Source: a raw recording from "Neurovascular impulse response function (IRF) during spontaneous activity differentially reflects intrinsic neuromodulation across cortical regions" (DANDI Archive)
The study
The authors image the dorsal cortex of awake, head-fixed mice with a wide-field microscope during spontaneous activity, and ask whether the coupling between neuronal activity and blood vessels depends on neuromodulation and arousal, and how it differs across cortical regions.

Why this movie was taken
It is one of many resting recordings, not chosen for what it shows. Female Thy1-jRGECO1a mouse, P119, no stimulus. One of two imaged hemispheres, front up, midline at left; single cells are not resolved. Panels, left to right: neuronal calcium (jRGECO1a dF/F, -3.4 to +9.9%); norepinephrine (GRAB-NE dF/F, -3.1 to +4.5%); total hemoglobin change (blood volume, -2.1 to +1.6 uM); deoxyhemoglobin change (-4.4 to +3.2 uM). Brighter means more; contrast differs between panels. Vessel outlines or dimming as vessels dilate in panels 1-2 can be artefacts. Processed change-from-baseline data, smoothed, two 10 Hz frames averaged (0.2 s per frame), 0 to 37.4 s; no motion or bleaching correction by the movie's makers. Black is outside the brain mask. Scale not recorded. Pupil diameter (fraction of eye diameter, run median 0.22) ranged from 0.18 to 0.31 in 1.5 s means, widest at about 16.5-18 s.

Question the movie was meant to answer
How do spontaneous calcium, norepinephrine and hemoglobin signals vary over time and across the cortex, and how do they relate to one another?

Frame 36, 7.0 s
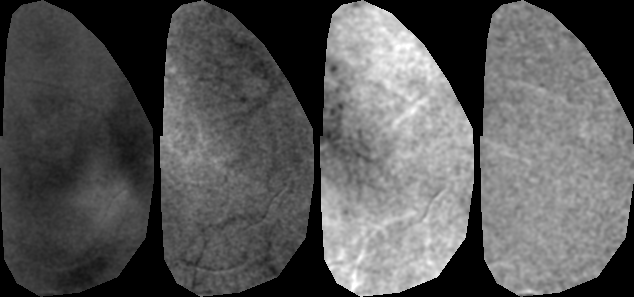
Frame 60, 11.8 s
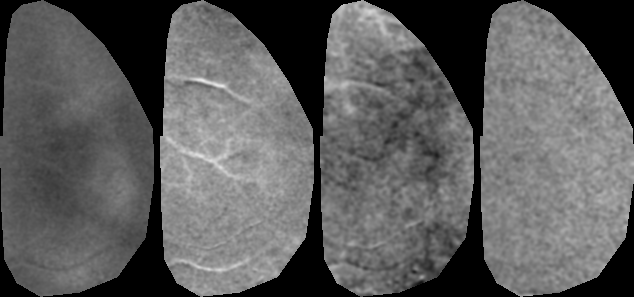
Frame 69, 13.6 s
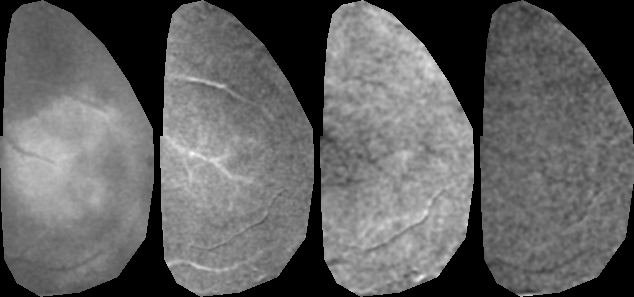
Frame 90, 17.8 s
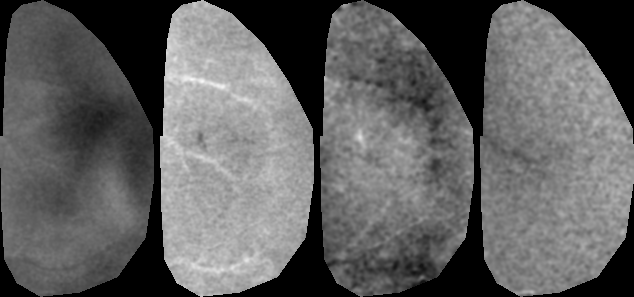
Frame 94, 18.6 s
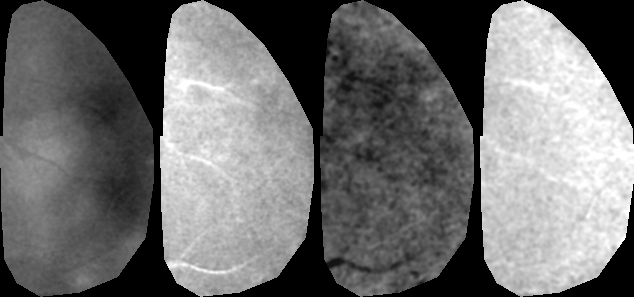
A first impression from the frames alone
Vascular refractory window: medial-central bursts get no hyperemia in the seconds after a large hyperemia. Seen: after the 3.2 s hyperemia the same patch is blood-poor from 6.4 s to about 12.8 s while anterior and lateral cortex refill around it, and its 10.6 s calcium burst raises no local blood volume. After the 17.0 s hyperemia the 20.2 s burst fails in the same way, and the 23.4 and 25.4 s activity adds nothing local. After a long interval the 34.8 s burst does get its branching hyperemia by 35.8 s. Inference: uncoupled bursts cluster in a post-hyperemic undershoot, so recent vascular history, not only current arousal, may set neurovascular gain. Alternatives are lingering adrenergic tone after each arousal episode, since both large hyperemias came with NE surges, or the simpler fact that the failing bursts were weaker or briefer.

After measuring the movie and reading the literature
Small bursts, little blood; refractory vessels not shown
Four short bursts of activity in one patch of mouse cortex brought little local blood after a large surge, but they were at least about ten times smaller than the ones that did, so vessels that stop responding are not shown, although a milder dulling after a surge is not ruled out.

The decisive tests, paired stimulation at set intervals and adrenergic block, cannot be run on these clips, and one pooled comparison went against my reading. I say this first.

The sequence the reader saw is there. Relative to surrounding cortex, patch blood volume rose about 1 uM near 3 s and 17 s, fell below the surround between, and rose 0.7 uM near 35 s. None of the four named bursts gave a clear local increase. The patch was chosen from the first two surges, so those are strong by construction.

The bursts are not comparable. Summed local calcium was 0.12-0.59 %.s for the four failures and 5.8-12.6 for the three successes. A brief burst at 29 s, twelve seconds after the last large surge, also did little. The patch was as blood-poor in the clip's first second as after the first surge, so that state need not be an after-effect.

A fixed response to local calcium reproduces the local trace (R2 0.76 in sample). With surround blood volume added and the alleged windows left out of training, one of the four failures falls clearly short (-0.28 uM at 10.6 s), one exceeds prediction (+0.24) and two are near it. Much of that fit is the shared surround signal: calcium alone explains raw blood volume poorly (0.22) and misses the 10.6 s burst by 0.89 uM. Norepinephrine rises near 12 s with a cortex-wide fall, but adding it did not remove the shortfall.

Across 426 bursts in six movies from three mice, recent local hyperemia made no difference (-0.011 SD, CI -0.109 to 0.092); an injected halving of drive was detected. Larger bursts (n=210) lean the other way: -0.111, CI -0.278 to 0.058, lower in four of six movies and two of three mice. One raw comparison, adjusted for size, duration, norepinephrine and starting blood level, excludes zero (-0.202, CI -0.357 to -0.017); it was one of several, uncorrected, and a stricter definition of hyperemia did not reproduce it (CI -0.316 to 0.082). Complete failure is excluded for larger bursts; a halving is only borderline excluded. Regions within a movie are not independent, and the short excerpts tie long intervals to late times.

Near-linear coupling in awake mice is known (PMC9235295), as is a post-stimulus undershoot (PMC12604857). The source paper was not found; its abstract does not mention vascular history. Seen: small bursts bring little blood, as predicted. Untested: mechanism. A refractory window is not supported; a partial loss of gain for larger bursts stays open.

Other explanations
1) Norepinephrine-linked global constriction (about 40% as contributor). For: cortex-wide HbT falls near 5.6, 12 and 18.6 s accompany NE rises. Against: adding NE raises patch CV R2 only 0.22 to 0.27 and leaves the 10.6 s shortfall at -0.71 uM; NE dimming follows vessel outlines, so crosstalk is possible.
2) Partial history-dependent gain (about 18%). For: 10.6 s residual; negative lean for larger bursts in 4 of 6 movies and 2 of 3 mice, one adjusted comparison excluding zero. Against: 20.2 s burst above prediction; all-burst null; 1.5 SD definition not significant; complete failure excluded. The single-patch interaction test had no power.
3) Linear post-stimulus undershoot (about 30% as contributor): local dips at about 6 and 18.6 s; it adds to later responses rather than lowering gain, and local calcium is also low then (-0.44%).
4) Slow medial-anterior HbT gradient unrelated to prior hyperemia (about 50% for the blood-poor look): present at 0-1 and 13-13.8 s and about 28.8 s.
5) Processing or excerpting: surround subtraction can turn a surround rise into a local dip; 8-bit conversion, smoothing and 0.2 s averaging cannot plausibly make a tenfold calcium difference; the 37 s excerpt ties long intervals to late clip times and hides earlier history. Residual hemoglobin correction errors in calcium are untested.

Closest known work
Nearest opened: PMC9235295 (passages): awake mice, blood signal in spontaneous and visual activity well described by firing convolved with one filter about 3 s wide; calls coupling approximately linear. Same principle as our explanation; it uses ultrasound and electrodes, and the passages read contain no refractory test.
PMC12604857 (passages): awake mice, blood-volume undershoot at 2-4 s after brief whisker stimulation, absent after type-I nNOS neuron ablation; no second-burst test in the passages read.
PMC11002944 (passages): depression of responses to microstimulation; passages read do not concern vascular refractoriness.
PMC10352318 (abstract only, a check, not opened): arousal occludes evoked responses in neonatal mice.
Dataset abstract (opened): NE- and arousal-dependent response function.
Left as new: nothing established; only the untested possibility of partial gain loss for larger bursts.

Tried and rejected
Per-region interaction of predicted response with past HbT: mixed signs, no power in the single patch. Calcium-only and calcium+NE models of raw HbT: CV R2 0.22-0.27. Whole-field model: CV R2 at or below 0.21 in every movie, mostly negative. With hyperemia at 1.5 SD the NE-adjusted all-burst test just fails to detect the injected halving (CI -0.272 to 0.003), so its null there is not counted. Not run: pupil as covariate (no usable trace in some movies); full 10-minute runs; paired stimulation and adrenergic block (impossible here); resampling by animal (3 mice).

